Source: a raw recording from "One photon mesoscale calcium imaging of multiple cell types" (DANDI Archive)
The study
The collection holds one-photon widefield calcium imaging of the dorsal cortex of mice with GCaMP6 in one class of neuron: excitatory neurons (imaged awake and under anaesthesia) or PV, SOM or VIP inhibitory interneurons (imaged awake). It was made so that cortex-wide activity can be compared across brain states and cell types.

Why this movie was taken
It is one recording of many, not chosen for what it shows, and may be uneventful. Mouse SLC10, awake, GCaMP6 in excitatory neurons; no stimulus or behaviour is recorded. Both hemispheres are seen from above, front at the top. Left: fluorescence at 470 nm excitation, blood vessels dark. Right: 470 nm dF/F minus 395 nm (largely calcium-insensitive) dF/F, each against the pixel's median in this clip, from -3.2% (black) to +4.3% (white); brighter means more calcium. Signals are pooled; single cells are not resolved. Vessel-shaped changes and flicker outside the brain are residual blood or movement signals. Each wavelength was taken at 10 Hz; 3 raw frames are averaged per frame, giving 200 frames from 0 to 59.7 s, an excerpt of a longer run. The right panel is smoothed; no motion or bleaching correction. Scale not reliably recorded.

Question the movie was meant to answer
How does the pooled calcium signal of excitatory neurons vary over the dorsal cortex and over time in an awake mouse, and how do the two hemispheres compare?

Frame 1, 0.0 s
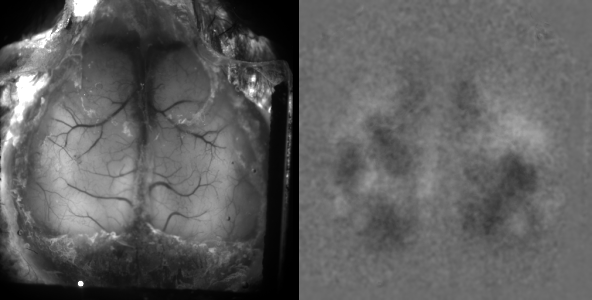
The dorsal cortex of an awake mouse lies exposed to the camera here, its two hemispheres divided by the midline sinus and crossed by branching surface vessels. Excitatory neurons carry GCaMP6: when they fire, calcium enters through voltage-gated channels, binds the sensor and raises its fluorescence. Each cortical spot pools many cell bodies, dendrites and axons, probably weighted toward the superficial layers, and GCaMP's slow decay smooths fast spiking. In other widefield work, matching areas of the two hemispheres tend to rise and fall together even without overt movement, probably in part through the corpus callosum (PMC6510533); thalamic input, movement and arousal also shape cortical activity. This recording follows such ongoing activity without a known stimulus.

At the start the cortex is in a patchy, moderate state, with no widespread activation. Excitatory calcium sits below its clip median in posterior, probably visual, cortex on both sides and in medial frontal cortex, with further low patches in central and lateral cortex on the left and a larger posterolateral one on the right. A right anterolateral region, probably somatosensory, is raised by about 1%, while its left counterpart is almost at its median. The hemispheres therefore match only loosely at this moment. Low signal means less calcium than usual, not silence or active inhibition; residual blood signal could contribute.

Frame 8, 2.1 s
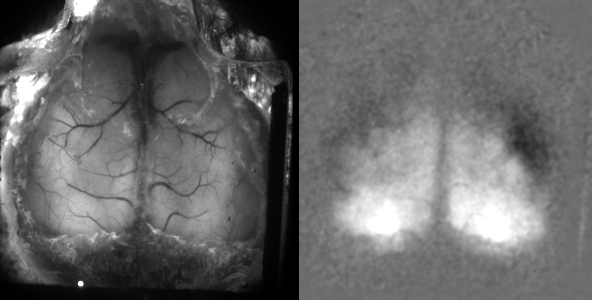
The excitatory network passes from patchy activity to a large, nearly mirror-image activation of posterior and medial cortex. It begins as local events: by 1.5 s calcium has risen in matched medial frontal, lateral (probably barrel somatosensory) and posterior (probably visual) foci. The frontal pair has faded by 1.8 s while the posterior pair strengthens, and within the next 0.3 s the rise fills the territory between them, peaking in visual cortex. Firing is therefore probably recruited through recurrent connections, with callosal links or shared thalamic and arousal input synchronising the sides. Movement, arousal or spontaneous activity could each have triggered it.

Anterolateral cortex goes the other way, dropping below its median by 1.8 s and staying lowest on the right, so this is not a uniform brain-wide rise. Its neurons have probably lost excitatory drive or are being inhibited. The speed and areal pattern favour calcium over blood flow, which usually changes more slowly, though residual blood or movement signal may contribute.

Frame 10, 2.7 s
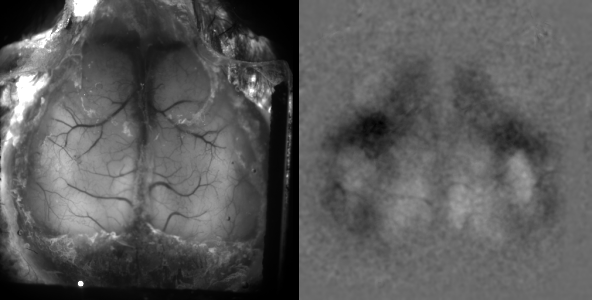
The large posterior activation ends almost as fast as it arose: by 2.4 s excitatory calcium has fallen steeply across posterior and medial cortex, leaving modest foci in visual cortex. Because calcium clearance and GCaMP unbinding slow the fall, firing probably dropped sharply just after the peak. Spike-triggered potassium currents, synaptic depression, recruited interneurons or loss of a shared input could each end such a burst; this signal cannot separate them.

Activity also shifts between areas. Paired anterolateral frontal strips, probably motor cortex, rise at 2.4 s and largely fade by 2.7 s. The low anterolateral, probably somatosensory, territory becomes clearly bilateral, and by 2.7 s it extends into medial frontal cortex and is deepest on the left. Just behind it, a lateral focus, probably barrel cortex, rises on both sides, more on the right, while medial posterior cortex stays mildly raised. The hemispheres thus share the pattern but differ in strength, as expected if linked circuits also receive side-specific drive.

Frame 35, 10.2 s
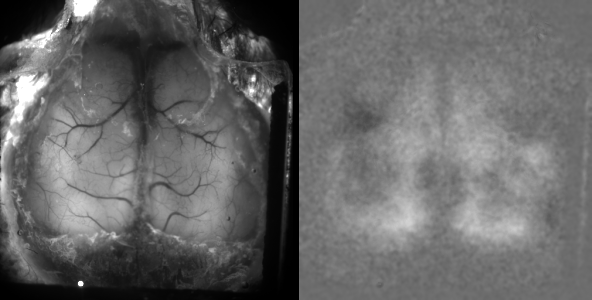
Excitatory activity swings between posterior and anterolateral cortex, with one-sided posterior rebounds in between. At 3.0 s right posterior and central cortex reactivates strongly while left visual cortex is already low, so the sides briefly part. By 3.9 s posterior cortex is far below its median on both sides, deepest on the left, and it stays low past 4.5 s. At 5.1 s anterolateral areas, probably motor and somatosensory, are raised while central cortex stays low. At 6.3 s left visual and central cortex activates with anterolateral cortex low, and 6.6 s resembles 2.7 s. Posterior cortex is low again at 7.8 s, most deeply in midline strips, probably retrosplenial, and anterolateral cortex is raised at 9.0 s, when right visual cortex has recovered ahead of the left; by 10.2 s both are active.

Long-range connections and shared thalamic or arousal input probably recruit these networks in turn; two uneven rounds do not establish a rhythm. The first posterior low mixes blood and reduced firing: the reference signal falls by 3–4% with vessel outlines, about 1.5 s after the 2.1 s burst, but the calcium low outlasts its recovery. The second low has only about a 1% reference fall, so reduced firing probably dominates.

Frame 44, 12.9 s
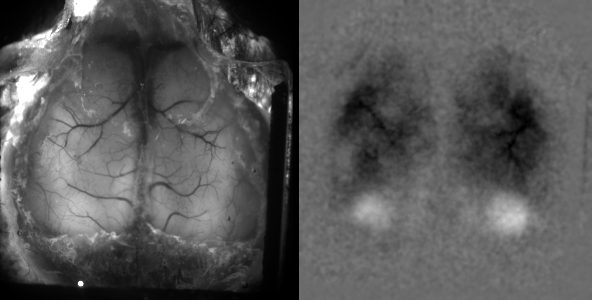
Excitatory activity now passes between networks within fractions of a second. Visual cortex drops laterally by 10.5 s. At 11.1 s matched anterolateral strips, probably motor and anterior somatosensory cortex, activate strongly while the area behind them, probably barrel cortex, is low. By 11.4 s those strips have lost half their signal and medial and posterior cortex is active, more strongly on the left; by 12.0 s the strips are still moderately raised. Such bilateral recruitment could accompany a movement or arise spontaneously.

Between 12.0 and 12.3 s anterolateral cortex drops below its median, and by 12.9 s a deep bilateral low covers most of frontal and central cortex. Branching vessels stand out dark within it, 1.5–1.8 s after the 11.1 s activation, and the reference signal has been falling there since 11.7 s, to about 2.5% below its median. Dilation and extra haemoglobin absorption therefore probably add to a fall in firing. Paired posterior foci, probably visual cortex, brighten against this low, more on the right, suggesting separate local drive.

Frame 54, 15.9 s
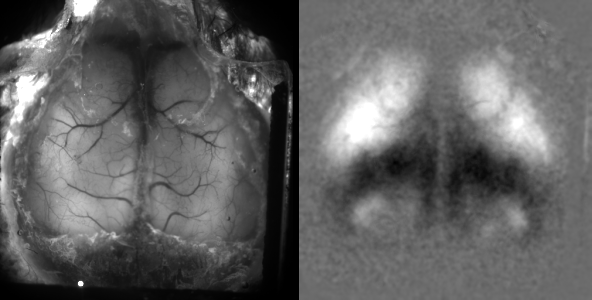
Excitatory activity swings from a prolonged anterolateral low to a strong bilateral activation of motor and probably anterior somatosensory cortex. The low lasts past 13.8 s and deepens on the left within 0.3 s; it persists near 2% below the median at 14.4 s, when the blood reference there has already returned to baseline, so its later part is probably reduced firing. It eases by 15.0 s. Meanwhile posterior cortex stays active in changing patches: the stronger lateral visual focus switches from right to left by 13.5 s, medial posterior foci rise at 13.8 s, and at 14.1 s the lateral pair activates strongly and almost equally on both sides.

At 15.3 s both visual cortices and medial posterior cortex activate broadly. Anterolateral cortex has begun to rise by 15.6 s and by 15.9 s is far above its median, strongest on the left, while visual activity shrinks to small foci. That rise is too fast for blood flow alone. The central and medial band between them falls lowest. Unlike at 11.1 s, the low lies centrally rather than in barrel cortex, so the two anterolateral activations share a front but not a whole layout. Movement-related or arousal input could recruit it, with local inhibition or lost drive quieting the band; no behaviour was recorded to test this.

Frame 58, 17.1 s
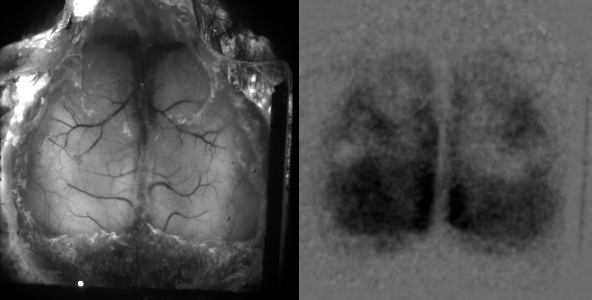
Excitatory activity passes through three bilateral layouts in under a second, then falls across almost the whole dorsal cortex. By 16.2 s the anterolateral activation has largely faded and both visual cortices brighten. They lose that calcium by 16.5 s, leaving modest paired central foci, probably medial somatosensory or parietal. At 16.8 s matched frontal foci, probably motor, and lateral foci, probably barrel somatosensory, activate together, as linked sensorimotor areas might around a movement.

By 17.1 s these have collapsed and most areas lie below their median, lowest in posterior and midline strips, probably retrosplenial. The strips deepen from 16.5 s, having sat low since the broad posterior activation of 15.3 s ended. Uncorrected fluorescence there falls by about 4% while the blood reference falls by only about 1%, so reduced firing probably dominates, through lost thalamic or arousal drive, adaptation or inhibition, with a smaller contribution from absorption. The sides match closely, although right central cortex stays less depressed than left.

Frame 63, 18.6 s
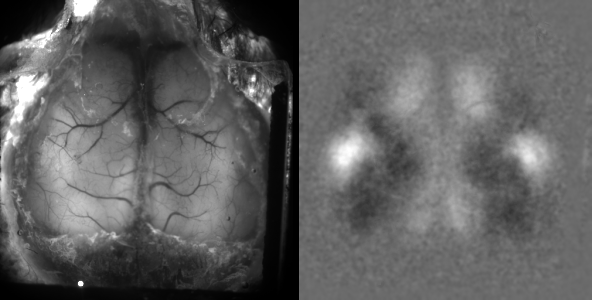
Excitatory activity re-emerges from the widespread low in separate bilateral networks, ending in strong co-activation of lateral cortex, probably barrel, and medial frontal cortex, probably motor. The low persists at 17.4 s, but by 17.7 s the frontal pair and a right lateral strip rise, fading by 18.0 s. The posterior midline areas, probably retrosplenial, are among the lowest at 17.4 s, ease within 0.3 s and become the most active at 18.3 s, more on the right. So fast a recovery, with little change in the blood reference, supports reduced firing as the main cause of that low.

By 18.6 s this posterior activity has shrunk while the lateral foci peak, somewhat stronger on the left, echoing 16.8 s. Barrel and frontal motor areas are directly connected, but in whisking mice barrel activity depends more on thalamic and secondary somatosensory input than on motor cortex (PMC10860602), so shared thalamic drive, a whisker movement or spontaneous activity could each recruit both. Central and posterolateral visual cortex read mildly low mainly because the reference has risen 1–3% above its median; the uncorrected fluorescence there is at or above its own median, so this is weak evidence for reduced firing.

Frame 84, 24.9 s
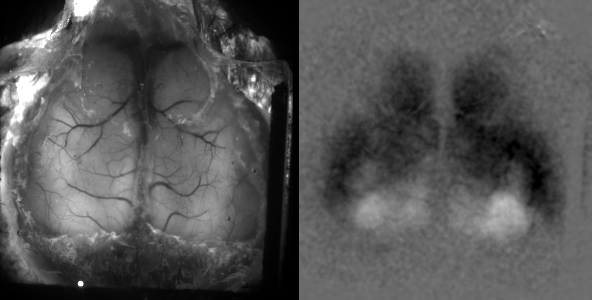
Excitatory activity passes quickly through several bilateral layouts, then settles into a state in which visual cortex is active while most frontal, central and lateral cortex is low. The barrel–motor co-activation is gone by 18.9 s, replaced by central and visual activity. Paired lateral foci, probably barrel, return without the frontal pair at 20.1 s. At 20.7 s paired midline strips, probably retrosplenial, activate, more on the left, together with lateral foci. Anterolateral cortex reverses from low to raised at 21.6 s. At 22.2 s barrel and medial frontal cortex, probably motor, activate together again, nearly equally on both sides, so the pairing recurs within 4 s and probably reflects a coupled network. By 22.8 s anterolateral cortex is deeply low while barrel and visual foci are active.

The visual lead then changes sides: at 24.0 s the right is strong and the left weak, at 24.3 s the left leads, at 24.6 s both have faded, and at 24.9 s both return with the right ahead. The sensorimotor low deepens meanwhile, much as at 12.9 s. Visual cortex is thus driven separately from sensorimotor cortex, and each side partly independently. Lost thalamic or arousal drive could quiet the sensorimotor areas, but the reference falls by up to about 3% in central cortex and vessel outlines appear, so blood absorption contributes too.

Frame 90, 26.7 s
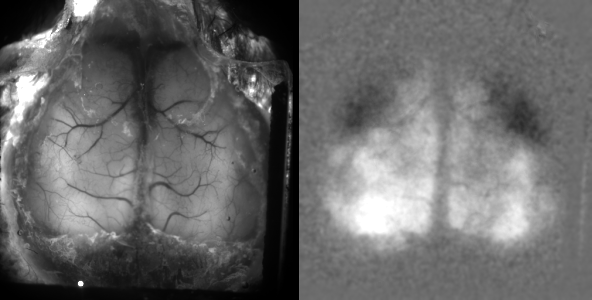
Excitatory neurons go from a near-global low to one of the strongest bilateral activations so far, through briefly independent local events. Visual cortex loses its activity by 25.2 s, leaving almost the whole dorsal cortex below its median. From 25.8 s the right barrel and visual areas recover ahead of the left; by 26.1 s left visual cortex has caught up. At 26.4 s two left foci, probably within barrel cortex, peak while both visual cortices dip.

By 26.7 s calcium has risen across posterior, central and medial cortex, most in left visual cortex, while anterolateral cortex falls. This repeats the 2.1 s layout, suggesting a recurring network state, probably recruited by shared thalamic or arousal input plus recurrent and callosal excitation. The left's final lead shows that being first to recover did not predict the stronger response. A rise within 0.3 s is too fast for blood alone, and the midline sinus rises far less than the cortex beside it; 0.3 s averages cannot show whether activity spread or began everywhere together.

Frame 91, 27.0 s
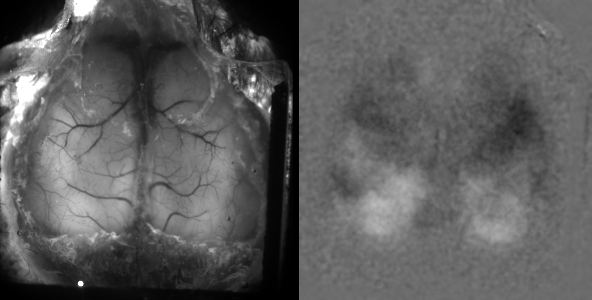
The broad activation collapses within 0.3 s, as it did after 2.1 s, so this network burst again ends abruptly as well as starting abruptly. Excitatory calcium drops from well above its median to near or below it across central, medial frontal and retrosplenial cortex. Both visual cortices stay moderately raised and are now closer in strength, because the left has lost more of its lead. Since GCaMP decay limits how fast the signal can fall, firing probably stopped almost everywhere near the peak, through adaptation, interneuron recruitment or loss of a shared input. Visual neurons may have kept some drive, or their calcium may simply be clearing from a higher peak.

The anterolateral low, probably somatosensory, spreads back and toward the midline, remaining deeper on the right. This drop is too fast for vessel dilation alone, though movement could contribute.

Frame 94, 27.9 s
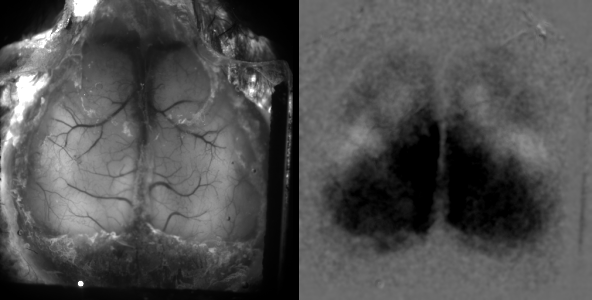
Excitatory cortex follows its burst with a deep, nearly mirror-image low over much the same territory: visual, retrosplenial and medial central cortex. By 27.3 s visual calcium has mostly faded, lingering slightly on the left, while lateral foci, probably barrel cortex, rise on both sides, more on the left, much as at 2.7 s. At 27.6 s the low is uneven, strongest in left medial central and posterolateral cortex, with medial posterior cortex less affected. Within 0.3 s that cortex also plunges, reaching the display floor, so the sides' deepest values cannot be compared.

Two processes overlap. The blood reference falls by 2–3% about 1 s after the 26.7 s burst, as expected if vessels dilate, so residual absorption probably deepens the low. But the final drop is steeper than the reference change over the same 0.3 s, so firing probably falls as well, through shared loss of thalamic or arousal drive, post-burst adaptation or inhibition. The midline sinus is less depressed than the cortex beside it, arguing against uniform dimming. Barrel cortex remains modestly active and anterolateral cortex partly recovers, so the sensorimotor areas are separately driven.

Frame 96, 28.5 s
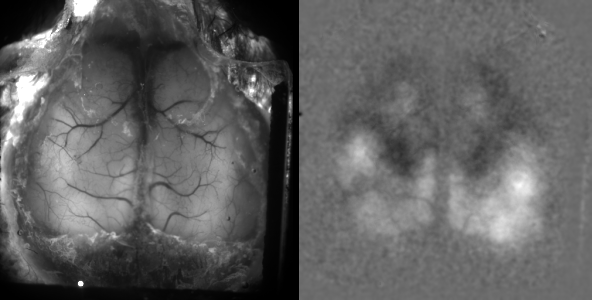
Excitatory neurons in posterior cortex rebound from the deep low to clear activation within 0.6 s. By 28.2 s calcium has returned close to its median across visual and retrosplenial cortex, with small lateral visual foci already rising, while medial central cortex stays low, more on the left, and the barrel activity has mostly faded. By 28.5 s both visual cortices and the paired retrosplenial strips are active, and lateral foci, probably in or near barrel cortex, have risen. The right side is stronger, and its lateral focus lies farther back than the left one.

Dilated vessels normally take seconds to recover, so this rapid reversal makes blood absorption a minor part of the 27.9 s low; a synchronous firing pause is likelier, although brief movement could contribute. Returning thalamic or arousal input, or neurons recovering from adaptation, could restart firing. Paired central patches, probably medial somatosensory or parietal, remain low, so recruitment is again area-specific.

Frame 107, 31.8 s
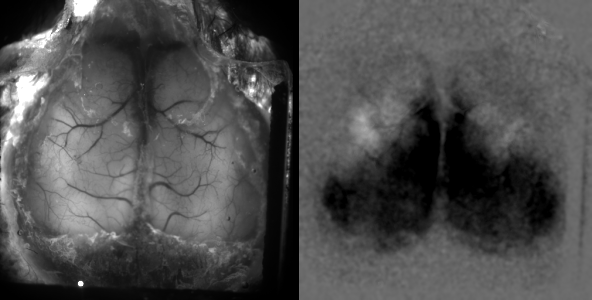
Excitatory cortex runs another cycle of rest, bilateral bursts and deep low. The posterior activity is gone by 29.1 s, with central and lateral cortex below their median, more so on the left. At 29.4 s right visual cortex activates strongly with only a weak left counterpart, and by 29.7 s it has faded. Within 0.3 s central, retrosplenial and lateral posterior cortex activate together, stronger on the left, while patches of visual cortex lag. This burst collapses by 30.3 s, with visual and retrosplenial cortex below their median, and a second one arises by 30.6 s in medial posterior and lateral visual cortex as anterolateral cortex falls. By 31.2 s only paired visual foci remain. Sides and networks are thus recruited in separate pulses rather than one moving wave.

The foci also collapse, and by 31.8 s visual, retrosplenial and medial central cortex are deeply low, reaching the display floor medially, while a left anterolateral, probably somatosensory, focus is raised with only a faint right counterpart. Similar lows followed the 2.1 and 26.7 s bursts by 1–2 s, which fits post-burst adaptation or lost shared drive, but also dilation. The blood reference falls by 2–4% here, so absorption probably deepens this low, though the visual drop within 0.6 s suggests firing stopped too.

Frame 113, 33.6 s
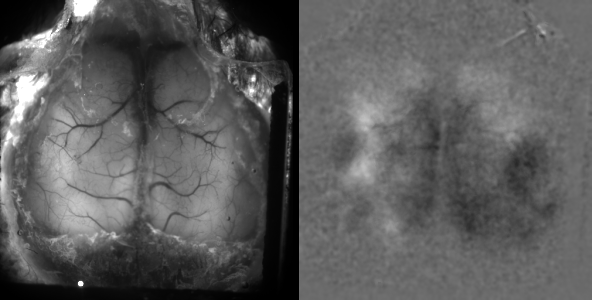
Excitatory cortex climbs out of the deep low, recovering first in barrel cortex while visual cortex lags. Medial posterior cortex eases by 32.4 s, even as the low spreads into frontal cortex. At 32.7 s lateral foci, probably barrel cortex, rise on both sides, and by 33.0 s they are strongly active, more on the right. Medial frontal, probably motor, cortex rises at the same time from about 2% below its median to just above it, so the 18.6 s pairing returns in weaker form. Whisker movement or shared thalamic input are possible triggers.

Left visual cortex nears its median at 32.7 s but drops again within 0.3 s, probably because firing falls again. Central and retrosplenial cortex recover more gradually over 1–2 s, slower than after 27.9 s, while the blood reference climbs back from about 4% below its median in retrosplenial cortex, so absorption matters more here.

The hemispheres then diverge: at 33.3 s activity persists mainly in right anterolateral cortex, but by 33.6 s two left lateral foci are active while right lateral cortex is low. Callosal coupling evidently does not prevent side-specific drive or inhibition.

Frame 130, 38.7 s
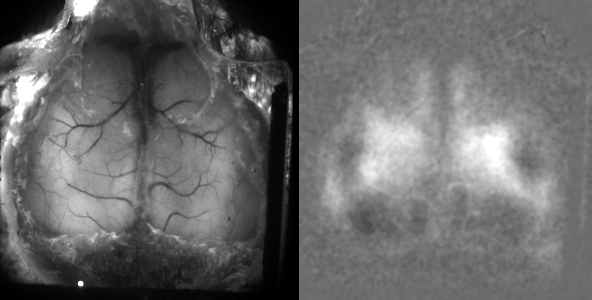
Excitatory cortex becomes still more one-sided before regaining bilateral symmetry, and central cortex, probably limb and trunk somatosensory, then becomes the most active region. At 33.9 s left posterior cortex activates while right posterolateral cortex is low; by 34.2 s both visual and central cortices are active. At 34.5 s the layout of 12.9 s returns: anterolateral cortex is deeply low on both sides while visual foci are active, more on the left. By 35.4 s the low is broad and deepest centrally, yet 0.6 s later paired central foci are strongly active with small visual ones, and they persist at 36.3 s. Blood volume rarely reverses so fast, so firing probably paused and restarted.

Visual cortex then reads low, more on the left, and by 37.8 s most posterior and central cortex is below its median. This is partly a raised reference: uncorrected left visual fluorescence is near its own median. By 38.4 s central cortex has activated strongly on both sides, and at 38.7 s it peaks higher on the right, with medial frontal strips, probably motor, and weaker posterolateral flanks. Visual cortex does not join, unlike in the 2.1 and 26.7 s bursts, so this is a different network. Limb or postural movement could recruit it through thalamic and sensorimotor connections, but spontaneous activity is equally possible.

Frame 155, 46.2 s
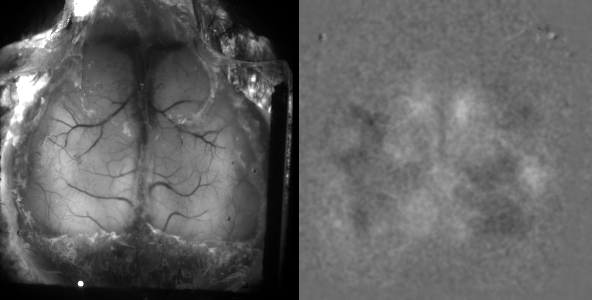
Excitatory activity stays high in central cortex through a visible movement, then shifts to a left visual focus, an anterolateral network and a weaker, lopsided state. Central, probably limb and trunk somatosensory, cortex peaks again at 39.6 s and stays raised past 40.2 s. Tissue outside the brain moves from 39.6 s, most sharply at 39.9 s, and keeps moving until about 41.7 s, while the brain itself hardly shifts. This begins about 1 s after the central activation at 38.4 s, so a movement-related drive is plausible, but not as simple feedback from the visible movement.

A left visual focus builds from 40.2 s to a strong peak at 40.8 s with almost no right counterpart, among the clearest asymmetries so far; at 41.1 s the right is only faintly active. By 42.0 s frontal and anterolateral cortex is raised, more on the left, while both visual cortices read mildly low until about 44 s. Uncorrected visual fluorescence is then at or above its median, the reference is raised 1–2% and surface vessels turn brighter than their surroundings. Less blood, with imperfect subtraction, probably makes this low; it is poor evidence for reduced firing.

Paired retrosplenial strips are raised at 44.1 s. A strong left lateral focus, probably somatosensory, has only a weak right counterpart at 44.7–45.0 s, and by 46.2 s a right lateral focus and paired medial frontal foci, probably motor, are modestly active, again indicating side-specific drive.

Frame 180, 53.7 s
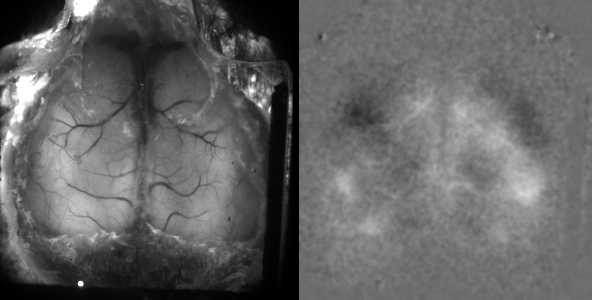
Excitatory cortex falls into a shallow broad low, then runs through a series of bilateral layouts led from alternating sides. The medial frontal activity fades by 47.4 s, and by 48.3 s most of the dorsal cortex reads below its median, deepest in matched anterolateral areas. At 49.2 s visual foci rise, brighter on the left. At 49.8 s lateral cortex, probably barrel, is strongly active with medial frontal cortex, probably motor, and the left lateral focus leads. This repeats the pairing of 18.6 and 22.2 s, seen more weakly at 33.0 s, and strengthens the case for a recurring coupled network, perhaps recruited by whisker movement. Activity spreads to anterolateral cortex by 50.4 s and fades by 51.3 s.

At 51.6 s paired midline strips, probably retrosplenial, activate strongly with left visual cortex, which peaks 0.3 s later. At 52.5 s anterolateral arcs and the strips are raised around low central cortex. A left barrel focus dominates at 53.1 s; by 53.7 s anterolateral cortex has dropped and the lateral focus is stronger on the right. The lead thus changes sides, probably through side-specific input.

Vessels stay brighter than their surroundings throughout and the blood reference sits about 1–2% above its median, so less blood than earlier probably exaggerates the shallow posterior lows; the fast reversals are neural.

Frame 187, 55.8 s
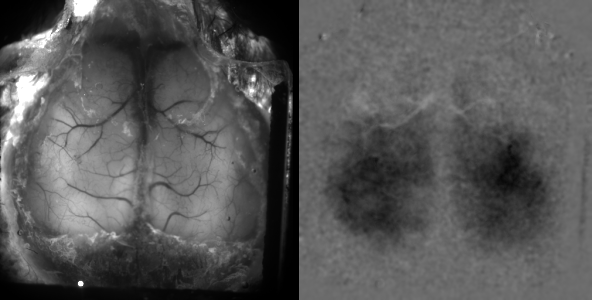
Excitatory cortex builds a brief retrosplenial-centred activation out of side-specific events, then falls into another bilateral low. At 54.0 s a right central focus, probably somatosensory, and a left visual focus peak; by 54.3 s both have faded and lateral cortex is active, more on the left. By 54.6 s paired midline strips, probably retrosplenial, rise sharply, the left one broader, with matched lateral (probably barrel) and visual foci. This resembles 20.7 s and suggests another recurring network, perhaps joined by shared thalamic input.

The strips lose this activity within 0.3 s, and by 55.2 s central and posterior cortex is well below its median while frontal and anterolateral cortex stays raised. That activity fades by 55.8 s as the low reaches right lateral cortex, its deepest point, and eases in medial posterior cortex. The collapse implies that firing dropped, through adaptation, inhibition or lost drive. Over most of the low the blood reference is near or above its median and the vessels are bright, so extra absorption does not explain it and imperfect subtraction may deepen it; in right lateral cortex the reference does fall, so absorption probably contributes there.

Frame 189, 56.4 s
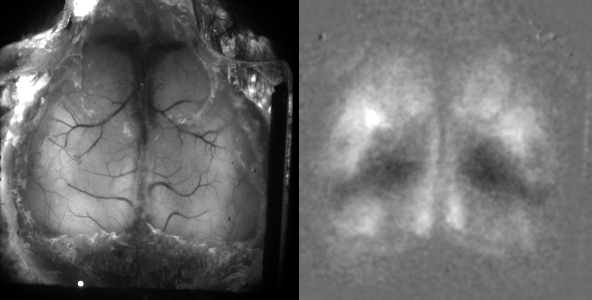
Excitatory activity restarts at the front of the cortex and reaches posterior midline areas about 0.3 s later. By 56.1 s matched frontal and anterolateral cortex, probably motor and anterior somatosensory, has risen, while medial posterior cortex, which had been easing, drops into a low that now fills both hemispheres almost to the midline. By 56.4 s the anterolateral activation is stronger, with its peak in a small left focus, and the paired retrosplenial strips and a left visual focus have gone from low to clearly raised; right visual cortex recovers less.

Blood absorption rarely reverses this fast, and the blood reference is already above its median at 56.1 s, so retrosplenial neurons probably paused and then fired together. An oblique central band, probably parietal and posterior somatosensory, reads low, more on the right. Uncorrected fluorescence there is above its own median, so the band is partly an effect of the raised reference; its neurons have probably been recruited less than their neighbours rather than silenced. The whole strengthens the 52.5 s layout as a recurring network state, perhaps recruited by movement or arousal.

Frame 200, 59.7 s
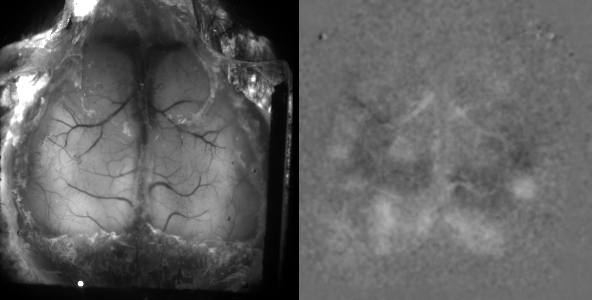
Excitatory activity passes through retrosplenial, barrel–motor and anterolateral networks in turn, and the clip ends in a weak, patchy posterior state. At 56.7 s the paired retrosplenial strips peak, more on the right, while anterolateral cortex is still raised; both have largely faded by 57.0 s. At 57.3 s lateral, probably barrel, and medial frontal, probably motor, cortex activate together, the strongest such pairing in the clip and nearly equal on both sides. It has gone by 57.6 s, when the retrosplenial strips are strongly active again and anterolateral cortex is near or just below its median.

By 58.2 s this has reversed: matched anterolateral strips, probably motor and anterior somatosensory, are bright, and retrosplenial and barrel cortex are low. Retrosplenial and anterolateral cortex can thus fire together or in opposition, probably depending on shared input. The strips last through 58.5 s, drop below their median at 58.8 s and return at 59.1 s, so their drive comes in repeated pulses, perhaps movement-related. Their left peak sits where it did at 56.4 s, a locally strong circuit or an uneven sensor signal. At 59.4 s both visual cortices activate equally while anterolateral cortex falls deeply low. By 59.7 s the visual activity is modest, and a lateral focus is clear only on the right. Bright vessel outlines persist, a residual blood signal.

